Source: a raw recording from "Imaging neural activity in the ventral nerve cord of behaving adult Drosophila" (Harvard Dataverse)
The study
The authors open the dorsal thorax of adult flies to image nerve cord neurons by two-photon microscopy while the tethered animal moves its legs on an air-supported ball.

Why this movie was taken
It is one of many trials collected to assess the functional properties of Moonwalker Descending Neurons (MDNs), known from earlier artificial-activation work on backward walking; whether this trial entered the published analysis is not stated. Left: x-z cross-section of the neck connective in an adult female (MDN > GCaMP6s, tdTomato), 0.123 µm/px horizontally; vertical is depth, scale unknown, and optics elongate spots. Spots are axon cross-sections, not individually identified; some may be other axons, and the fly's left/right is unrecorded. Cyan: GCaMP6s (calcium); red: tdTomato (activity-independent); white: both. Cyan rising relative to red reports calcium; shared changes suggest tissue motion, which is uncorrected. Each frame averages two scans, smoothed. Right: simultaneous infrared side view, one snapshot per frame; computed yellow marks pixels that moved during that frame. Steps and walking direction are not resolved. 300 frames, 0.821 s apart, 0-245.4 s; no air puff detected. No control group.

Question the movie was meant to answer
Does calcium in these axons change during spontaneous behaviour, in which spots, and how does any change relate in time to the fly's movement?

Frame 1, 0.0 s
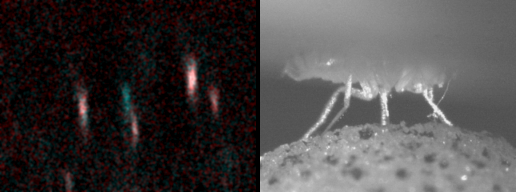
Moonwalker Descending Neurons carry commands from the brain to the leg circuits: in other work, two pairs of cell bodies in the brain send axons through the neck connective into the nerve cord, and activating them artificially makes flies walk backward. Here those axons are cut in cross-section on their way down, while the fly stands tethered on a ball. Spikes invading an axon open voltage-gated calcium channels, and GCaMP6s brightens as it binds the calcium that enters. It decays over about a second or longer, so this movie can show bouts of activity but not single spikes. The trial asks whether these axons become active without a stimulus, and whether that precedes, accompanies or follows movement.

The fly now appears to be standing still, its visible legs supporting it on the ball and no motion marked. Four axon profiles, two of them close neighbours, carry both GCaMP6s and tdTomato, and a faint one lies at the edge of the section. Beside one central profile, another is dominated by GCaMP6s. It could hold more calcium, express little tdTomato, or not be an MDN; one frame cannot separate these. This provides a starting point rather than a proven silent baseline.

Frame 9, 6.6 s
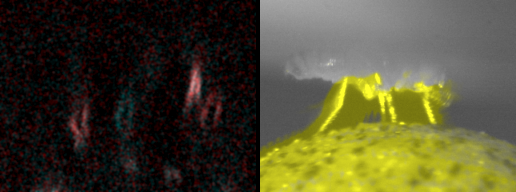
The fly switches from standing to vigorous leg movement, but its MDN axons show no clear calcium rise to match. Slight motion near the base of a leg at 3.3 s, then small leg shifts at 4.1 s, come before the legs and ball are both moving strongly by 4.9 s; the bout continues now. In the profiles carrying both markers, GCaMP6s does not gain on tdTomato. It slips below its starting balance instead, in the outer profile already while the fly still stands, so a little earlier calcium was probably being cleared at the outset. The split profiles probably reflect the connective shifting between the two averaged scans, not new axons.

Leg circuits and other descending neurons could probably drive this bout without strong MDN firing, which would fit a command used selectively for backward walking. Weak or brief spiking could still escape GCaMP6s. The GCaMP6s-dominated profile keeps its character through rest and movement, making low tdTomato expression or a different cell type more likely than a transient calcium rise.

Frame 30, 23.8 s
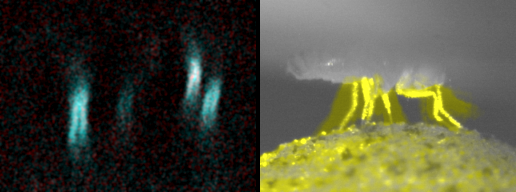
The presumed MDN axons have loaded with calcium together twice, and both times the rise began while the fly was moving its legs. In the middle of the first walking bout, GCaMP6s gains on tdTomato in the outer profile and the neighbouring pair from 7.4 s, peaks at 9.0 s at roughly two to three times its earlier balance, and is cleared by about 13 s while the legs and ball keep moving. A larger rise starts at 14.8 s, again during vigorous movement, with the outer profile ahead of the pair. Movement fades only at 17.2 s; the fly stands until 22.2 s while calcium keeps climbing, and the signal peaks at 23.0-23.8 s as the next bout begins. tdTomato did not rise to match, so tissue motion alone cannot explain this, and the central GCaMP6s-dominated profile did not brighten.

A signal climbing for about nine seconds probably needs repeated spiking. The shared rise suggests a common drive from the brain, electrical coupling between the MDN cell bodies, which makes them fire together in other work (PMC13001486), or both. Because GCaMP6s lags spiking, the firing behind the second rise started before the stop, not in response to it. It may help end the bout or belong to particular last steps, whose direction is unresolved. The first bout began without a rise, so this activity is not required to start moving.

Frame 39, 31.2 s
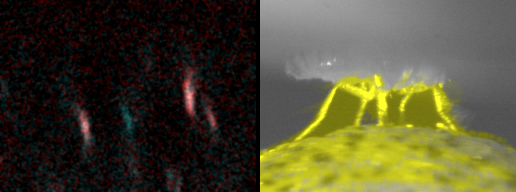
The MDN axons are clearing their calcium while the fly keeps walking. GCaMP6s is still strong at 24.6 s, roughly matches tdTomato by 27.9 s, and now falls below it in the outer profile and the neighbouring pair, as it did after the brief rise in the first bout. tdTomato persists in all three, and the GCaMP6s-dominated central profile keeps its signal, so the fall is not simply tissue motion or a general loss of green detection.

Spiking has probably dropped sharply, letting pumps and exchangers clear calcium faster than it enters. The excess signal decays with a time constant of about 3-4 s, so firing may have ended near the start of this bout, when the signal still looked high. The legs and ball move in every frame as the signal drains, so sustained MDN firing is not needed to keep them going. One possibility is that walking circuits, or the brain state behind them, suppress MDNs. Both rises so far began during leg movement, though, so any suppression is incomplete, and the drive may instead belong to particular steps or transitions.

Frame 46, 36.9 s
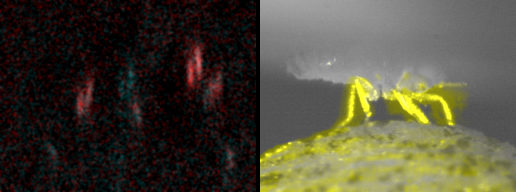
The fly moves from vigorous walking to what looks like slower stepping or leg repositioning, and its MDN axons stay at low calcium throughout. Ball motion is strong until 32.0 s, then becomes patchier and weaker from 32.8 s, while the legs keep changing posture and one now reaches out clear of the ball. GCaMP6s falls further below tdTomato in the outer profile and the neighbouring pair, so firing has probably stayed low for several seconds. The profiles shift and double as the connective moves, but their marker balance holds.

Less vigorous movement alone therefore does not bring back the rise seen around the earlier pause. That rise started with the legs still moving, so MDN drive probably needs something more than slowing: a decision to stop, a particular manoeuvre, or a brain state that only sometimes coincides with either. The next complete stop will help separate these. The central GCaMP6s-dominated profile again shows no matching change.

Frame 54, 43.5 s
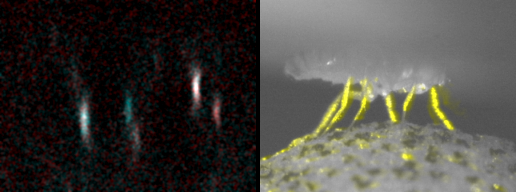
The MDN axons are reloading with calcium as a walking bout winds down, and, as at the first pause, the rise begins before the legs stop. Vigorous leg and ball motion returns at 39.4 s and continues through 41.0 s with tdTomato still dominant. At 42.7 s GCaMP6s starts to gain in the outer profile and one of the neighbouring pair, while the legs and ball still move. Now both are strongly loaded; the ball has nearly stilled and the legs shift only slightly. The pair's other member lags, still dominated by tdTomato, so drive or indicator response differs between axons. The central GCaMP6s-dominated profile shows no comparable gain.

Because GCaMP6s is slow, spiking probably began during movement. MDNs might help end the bout: one of their target neurons, Pair1, arrests forward walking when activated in other work (PMC8298091). A shared brain state might instead do both, or the last steps might be backward, since walking direction is unresolved. Two large rises that begin shortly before a stop make a link more plausible, but do not show cause.

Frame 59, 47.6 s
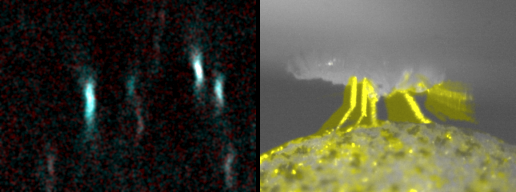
The lagging axon of the neighbouring pair has caught up, so three MDN axons are now loaded with calcium together, and they stay loaded as the fly starts walking again. The fly stands still at 44.3 and 45.1 s; GCaMP6s overtakes tdTomato in that axon during this pause and strengthens further in the outer profile. The legs and ball begin moving at 46.0 s and are vigorous by 46.8 s, without any clear loss of GCaMP6s so far.

The staggered onset probably reflects small differences in spiking, resting calcium or indicator level under a shared drive. The central profile with tdTomato stays dominated by it, so either not every labelled axon is recruited or this one is not an MDN.

The earlier sequence thus repeats: calcium starts rising before a stop, climbs through it and is high when the next bout starts. Firing could help prepare or launch certain bouts, but residual calcium from the stop could also span this short pause. If it drains during continued walking again, this firing is probably tied to the transition, although the brief rise within the first bout shows that a transition is not the only trigger.

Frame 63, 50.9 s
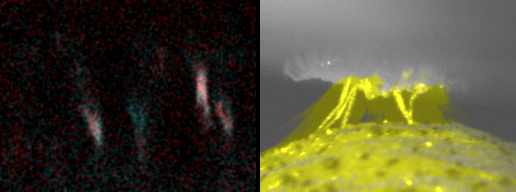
The MDN axons again clear their calcium while the fly keeps walking, as they did after the first pause. The outer profile and the neighbouring pair are still strongly loaded at 48.4 s. GCaMP6s weakens at 49.2 s, roughly matches tdTomato by 50.1 s, and is now outweighed by it in all three. tdTomato remains visible, and the central GCaMP6s-dominated profile keeps its character, so tissue motion alone is an unlikely cause.

A fall over about three seconds fits extrusion and buffering of calcium with little new entry. Firing therefore probably dropped sharply near the start of the bout, and the high signal in its first seconds was partly residue. One of the pair becomes tdTomato-weighted slightly ahead of the others, perhaps because its marker ratio differs.

Legs and ball move throughout, so this walking again continues without sustained high MDN calcium. Two cycles now favour suppression, or loss of drive, once walking follows a pause, but the brief rise within the first bout shows that established walking does not exclude MDN firing. A brief backward phase at the transition remains possible.

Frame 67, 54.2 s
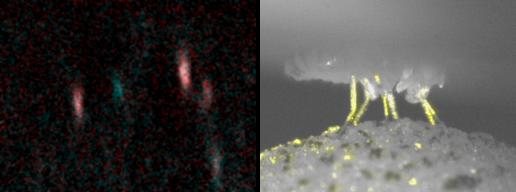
The fly brings this walking bout almost to a halt, but its MDN axons do not reload with calcium beforehand as they did at the previous stop. The legs and ball move strongly through 51.7 s, then less from 52.5 s; now the ball is nearly still and the legs shift only slightly. GCaMP6s stays below tdTomato in the neighbouring pair and falls further in the outer profile, which was still mixed at 51.7 s, so clearance has continued through the slowdown.

A bout can therefore wind down without a detectable MDN rise, which weakens my idea that their firing helps end it. Onset may be loosely timed to stopping, with the drive still to come, or the earlier rise may have reflected something particular to those last steps. Whether calcium climbs over the next seconds of standing will help decide.

The deep profile now seen below the pair was probably carried into the section as the connective shifted, so its appearance is not evidence of activity.

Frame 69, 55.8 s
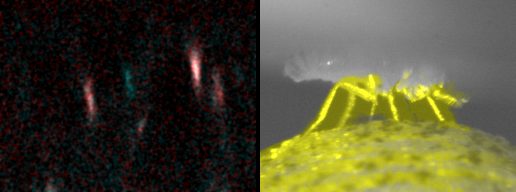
The fly restarts vigorous leg movement almost at once, with its MDN axons still low in calcium. The near-halt at 54.2 s gives way to strong leg and ball motion by 55.0 s, and this continues now. tdTomato still outweighs GCaMP6s in the outer profile and the neighbouring pair, and the GCaMP6s-dominated profile shows no gain.

The seconds of standing I hoped would test the link never came. A near-halt this brief may be a hesitation within one walking state. Its shortness alone does not explain the missing rise, because calcium at the two earlier stops began climbing while the legs still moved; whatever supplied that drive was absent as this bout slowed. Like the first bout, this restart needed no detectable MDN rise beforehand, which weakens the idea that MDNs routinely launch movement; a few spikes could still go undetected.

The profiles shift together, the deep one fades, and a small tdTomato-bearing profile enters beneath the GCaMP6s-dominated one, supporting movement of the connective rather than activity.

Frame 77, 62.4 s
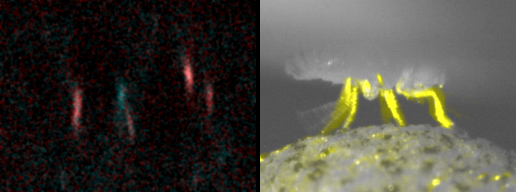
The fly lets a vigorous walking bout fade into smaller leg movements, while its MDN axons settle at low calcium and are not recruited again. Legs and ball move strongly through 58.3 s; ball motion then thins from 59.1 s and is nearly gone now, though the legs still shift. In the outer profile and the neighbouring pair, GCaMP6s sinks further below tdTomato, so the last calcium from the earlier rise has probably been pumped out without new firing to replace it.

This resembles the slowdown near 36.9 s and again shows that reduced movement alone does not drive these neurons. At 42.7 s calcium was already climbing as a bout wound down, so that slowdown probably involved an additional drive. A rise could still follow if the fly stops fully.

The small tdTomato-bearing profile I described as entering at 55.8 s persists and is probably the central one seen earlier. Its GCaMP6s-dominated neighbour shows no clear change in calcium.

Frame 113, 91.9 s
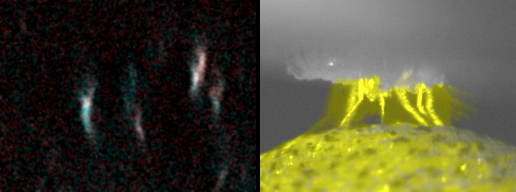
The MDN axons have gone through a long calcium episode that built up around a stop, waned during standing and is reviving as the fly walks again. The slowdown at 62.4 s first gave way to renewed vigorous movement. GCaMP6s edged up in the outer profile and the neighbouring pair from 64.9 s with the legs still moving, then climbed steeply at 67.3-68.1 s as the legs and ball stilled. It peaked near 70 s and fell only slowly through some 22 s of standing, so spiking probably continued well into rest. The central tdTomato-bearing profile again does not join.

By 89.5 s half to two-thirds of the rise was gone, with no leg movement and only a ventral body part, probably the proboscis, moving at times from about 79 s. Walking is therefore not needed for calcium to decline, which weakens my idea that established walking is what suppresses these neurons. Drive may instead be strongest near the stop and then adapt.

The legs and ball move again from 90.3 s. GCaMP6s is low at 91.1 s but now rises again, most clearly in the outer axon, so this is probably fresh firing during walking and not just residual calcium.

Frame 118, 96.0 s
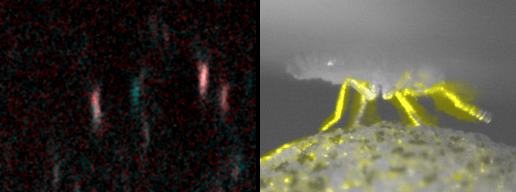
The MDN axons fire again briefly as walking gets under way, then clear their calcium while the legs keep moving. The renewed rise peaks at 92.7 s in the outer profile and both members of the pair, with the legs and ball moving vigorously, and largely holds at 93.6 s. It is about double the low point at 91.1 s, too large to be residue from the stop. GCaMP6s weakens at 94.4 s, and by 95.2 s tdTomato outweighs it in all three. The central GCaMP6s-dominated profile keeps its character.

During the long stop the signal fell over some 20 s; here most of it drains in about three. Firing probably continued at a waning rate while standing, produced a short burst early in the bout, then nearly ceased. The fast fall resembles the clearance after earlier rises, so it shows that firing stopped, not that walking stopped it. Walking, or its underlying brain state, may still suppress these neurons, but the burst began with walking already visible.

The ball has now almost stilled while the legs still swing, one reaching clear of it, and no reloading accompanies this slowdown yet.

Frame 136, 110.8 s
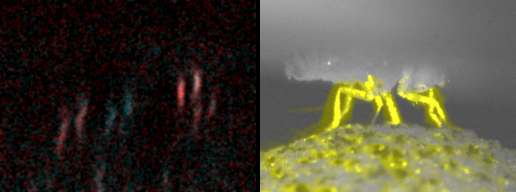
The MDN axons stay at low calcium through some 15 s of mostly vigorous leg movement, broken by a brief halt. The legs and ball almost stop at 97.7 s and move again by 98.5 s, with no rise. They then move strongly to about 106.7 s, and tdTomato outweighs GCaMP6s in the outer profile and the smaller member of the pair. The larger member carries slightly more GCaMP6s from about 102.6 to 107.6 s and loses it by 110.0 s; weak firing in one axon is possible, but the others do not share it.

At 108.3 s the ball nearly stills while the legs still shift, and the fly is moving again now, with no rise. Like the hesitation at 54.2 s, both slowdowns show that a short halt does not by itself recruit these neurons. The larger rises began before their stops were complete, so a different brain state or manoeuvre is a likelier requirement than a longer stop. The quiet also fits suppression, or absent excitation, during much of walking.

All profiles now double together, including the GCaMP6s-dominated one, so the connective probably shifted between scans; no axon has been added or activated.

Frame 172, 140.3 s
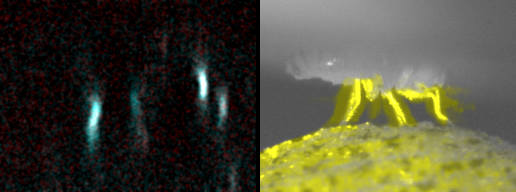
The MDN axons load with calcium twice while the fly keeps moving, so a stop is not needed to recruit them. The fly slows around 112.4-114.9 s without a rise, and its legs and ball then move in every frame from 115.7 s to now. From 126.4 s GCaMP6s gains in the outer profile and the neighbouring pair, peaks at 128.0 s at about two to four times its quiet balance, and drains over the next several seconds. A larger surge begins at 138.7 s and is well developed by 139.5 s, strongest in the outer profile. The GCaMP6s-dominated central profile shows no comparable gain and its tdTomato-bearing neighbour stays dim, so a tissue shift is an unlikely explanation.

Shared bursts of spiking probably began in each case during leg movement, more than 10 and 20 s after the last slowdown, so neither residual calcium nor a stop explains them. Suppression by walking is therefore not absolute, and MDNs fire in some kind of movement, perhaps a backward phase or turn, which this view cannot resolve. The rises at 14.8 and 42.7 s also began during movement, so they may belong to the same class, with a stop following. How quickly the calcium drains will show whether firing continues.

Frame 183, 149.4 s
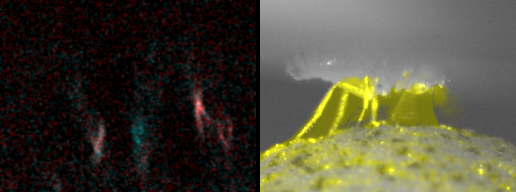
The MDN axons clear their calcium while the fly keeps moving its legs, more gradually than after most earlier rises. GCaMP6s is highest at 140.3-141.2 s, the smaller member of the pair peaking last, and is already falling at 142.0 s. All three are mixed by 143.6-144.4 s, the fall pauses around 146.1 s, and tdTomato clearly outweighs GCaMP6s by 147.7 s. The GCaMP6s-dominated profile keeps its character, which argues against tissue motion as the cause.

The pause and the slow tail suggest that some spiking continued at a lower rate, though a larger calcium load could also slow clearance. The fly moved throughout, so both the rise and the fall took place within one uninterrupted spell of movement. Standing is not needed to switch these neurons on, and any suppression by walking is incomplete or delayed.

The ball's motion is now patchier while the legs still swing. A slight gain in the outer profile now is too small to count as reloading.

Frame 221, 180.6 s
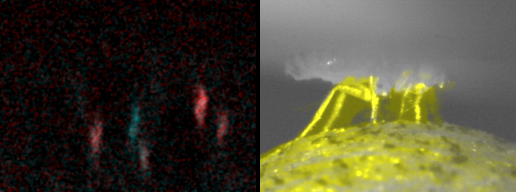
The MDN axons show one more small rise, then stay unrecruited for over 20 s while the fly keeps moving. GCaMP6s gains in the outer profile and the pair's larger member at 150.2-151.0 s, and only slightly in the smaller one. In the outer profile this reaches about a third of the 140.3 s surge and drains by about 157 s, with legs and ball moving throughout. From then to now tdTomato clearly dominates all three, apart from a slight paling near 165.0 s. This fits calcium settling to a low level with little new entry.

Ongoing leg movement, even with an appendage swinging clear of the ball at 169.9 s, is therefore not enough to recruit these neurons. Without a complete stop, the fly has passed through three episodes of MDN firing and then a long quiet. Something other than moving or standing probably gates them, such as a particular manoeuvre, walking direction or brain state.

The faint central tdTomato-bearing profile now looks more balanced than the others, so it probably has a different marker ratio or cell identity; it is too dim to count as active.

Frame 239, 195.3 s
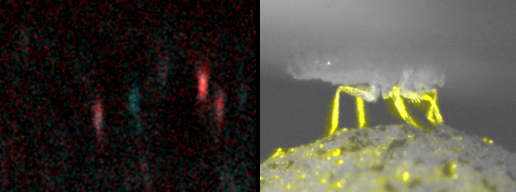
The MDN axons stay at low calcium as the fly eases from vigorous movement into slower leg shifts, so this slowdown has not recruited them so far. Legs and ball move strongly through 185.5 s. Ball motion drops at 187.9 s, partly returns at 190.4 s, then thins until little remains now, while the legs keep changing posture. tdTomato outweighs GCaMP6s in the outer profile and the neighbouring pair; a slight paling of the pair's larger member at 192.9 s is gone now, too small and brief to count as firing.

Like the slowdowns near 36.9 and 62.4 s, this suggests that slowing and leg repositioning do not by themselves supply the drive. Within a few seconds of the second of those, after renewed movement, calcium rose as the fly came to a fuller stop, so the next seconds are informative.

The central tdTomato-bearing profile fades while faint ones appear nearer the surface and at the edge. The connective has probably shifted with the posture change, so these are not newly active axons.

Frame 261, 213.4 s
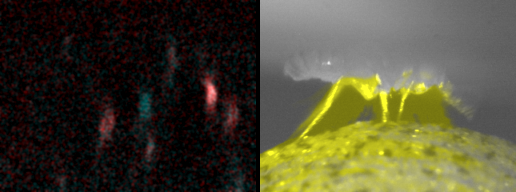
The MDN axons remain unrecruited through renewed vigorous movement and a brief halt. The legs and ball are moving strongly again from 196.2 s. At 201.9 s the ball stills and the legs barely shift, and by 202.7 s both move vigorously, with no rise before, during or after this halt. tdTomato outweighs GCaMP6s in the outer profile and the neighbouring pair throughout; the pair's larger member is slightly paler from 212.6 s, too little to count as firing.

The axons have shown no shared rise since the small one at 150-152 s. The GCaMP6s-dominated profile is still clearly detected, so lost sensitivity is an unlikely reason. Leg circuits and other descending pathways can probably sustain this activity with little MDN input. The long quiet fits suppression, or absent drive, in an active state, and this halt, like those at 54.2 and 97.7 s, shows that stopping briefly is not a trigger in itself.

The central tdTomato-bearing profile reappears and the near-surface one comes and goes, probably as the connective moves through the section.

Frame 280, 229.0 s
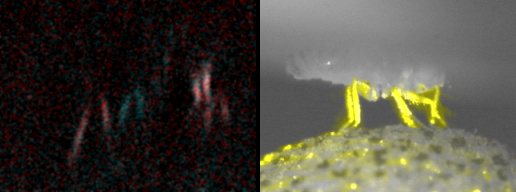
The larger axon of the neighbouring pair may be starting to take up calcium as the fly winds down, after a long stretch with its MDN axons quiet. From 213.4 to 226.5 s the legs and ball keep moving, the ball more patchily later, and tdTomato outweighs GCaMP6s in the outer profile and the pair. GCaMP6s starts to gain in the pair's larger member at 228.2 s, with the legs and ball still moving, and is now at about double its earlier balance while the ball is nearly still and the legs shift only modestly. The outer profile looks slightly paler in only one of its two copies, and the smaller member remains tdTomato-weighted.

The GCaMP6s-dominated profile also splits but does not brighten, so connective motion explains the doubling better than the changed balance. If real, this would resemble the staggered onset at 42.7 s, with spiking beginning before a complete stop. It is weak and confined mainly to one axon, so it does not yet establish recruitment. A rise spreading to the other axons would suggest that the same drive survives long activity; a fade would make this another isolated fluctuation.

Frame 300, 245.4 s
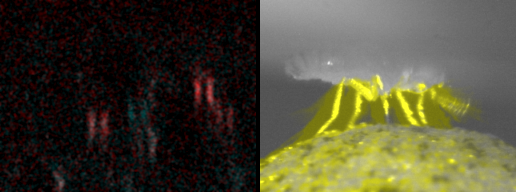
The fly finally comes to a complete stop, yet its MDN axons are not recruited. The weak gain in the pair's larger member at 228.2-229.0 s fades by 231.4 s without spreading, so it was at most brief, weak firing in one axon. Legs and ball are motionless from about 233.9 to 238.0 s, while tdTomato strongly outweighs GCaMP6s in the outer profile and the neighbouring pair. Movement returns at 238.8 s and continues now, again with no rise.

Standing is therefore not sufficient to recruit these axons, even for four seconds. The GCaMP6s-dominated profile remains about as bright as at the start, making lost sensitivity unlikely, though very weak spiking could be missed. The central tdTomato-bearing profile brightens in both markers during the stop, as expected from a shift of the section, not from activity.

Across this trial, three MDN axons load with calcium together, and their rises begin while the legs are still moving, some just before a stop and others with no stop nearby. A brain state or manoeuvre, not movement or standing as such, probably gates them. A backward-walking role remains untested here because walking direction is unresolved.

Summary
Moonwalker Descending Neurons carry brain commands through the neck to leg circuits. Spiking admits calcium, which GCaMP6s reports slowly; tdTomato provides an activity-independent reference. Three presumed MDN axons, the outer profile and the neighbouring pair, repeatedly loaded with calcium and cleared it. The first walking bout began without a rise, but a brief one came within it, peaking at 9.0 s. A larger rise began at 14.8 s, before the stop at 17.2-22.2 s, peaked near 23.8 s and fell by 31.2 s during walking. The next began at 42.7 s, just before a short stop, and cleared by about 51 s. Calcium edged up from 64.9 s, climbed steeply as the fly stopped at 67.3 s and waned over 22 s of standing. It rose again briefly at 91.9-93.6 s, early in the next bout. Further rises peaked at 128.0, 140.3-141.2 and, weakly, 150.2-151.0 s, all during uninterrupted movement. No shared rise followed, even during the stop at 233.9-238.0 s. Shared drive from the brain, electrical coupling between MDNs (PMC13001486), or both probably recruit these axons together in particular states.

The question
The movie answers partly. Calcium does change during spontaneous behaviour, in the outer profile and the neighbouring pair; the GCaMP6s-dominated profile and the central tdTomato-bearing profile show no comparable rise. The rises first became detectable while the legs were moving. Three ran on into a stop, at 17.2, 44.3 and 67.3 s; the others (9.0, 92.7, 128.0, 140.3 and 150.2 s) did not. The fly moved in about four-fifths of frames, so onset during movement is partly expected by chance. Walking onset without a rise (4.9 s), brief halts without one (54.2, 97.7 and 201.9 s) and standing without one (233.9-238.0 s) show that neither moving nor stopping is sufficient. GCaMP6s kinetics, uncorrected motion, a display that saturates at the strongest peaks and unresolved walking direction prevent exact spike timing, a test of backward walking or any causal conclusion.

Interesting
1. Calcium waned over some 20 s of standing (70-89.5 s), whereas falls during movement mostly had time constants of about 2-4 s. Firing probably persisted, weakening, during that stop. Walking need not be what ends it: at the start of this fly's next trial the GCaMP6s/tdTomato balance more than halved within about four seconds of standing. Confidence is fairly high for the difference and low for the mechanism. Electrical recording from MDNs would test it.

2. The large rises at 14.8 and 42.7 s preceded their stops, while those at 128.0 and 140.3 s came with no stop. MDNs may help end some bouts, since their target Pair1 arrests forward walking when activated (PMC8298091), or may fire during brief backward steps or turns. Confidence in the timing is high, in either explanation low. Ball rotation tracked over many trials could separate them.

3. The axons were not perfectly matched: the outer one led at 15.6 s, the pair's smaller member lagged at 43.5 s, and its larger member alone gained weakly at 228.2-229.0 s. Individual MDNs may differ in input or threshold, or merely in indicator level. Confidence is low to moderate. Single-cell labelling with faster, motion-corrected imaging would distinguish these.

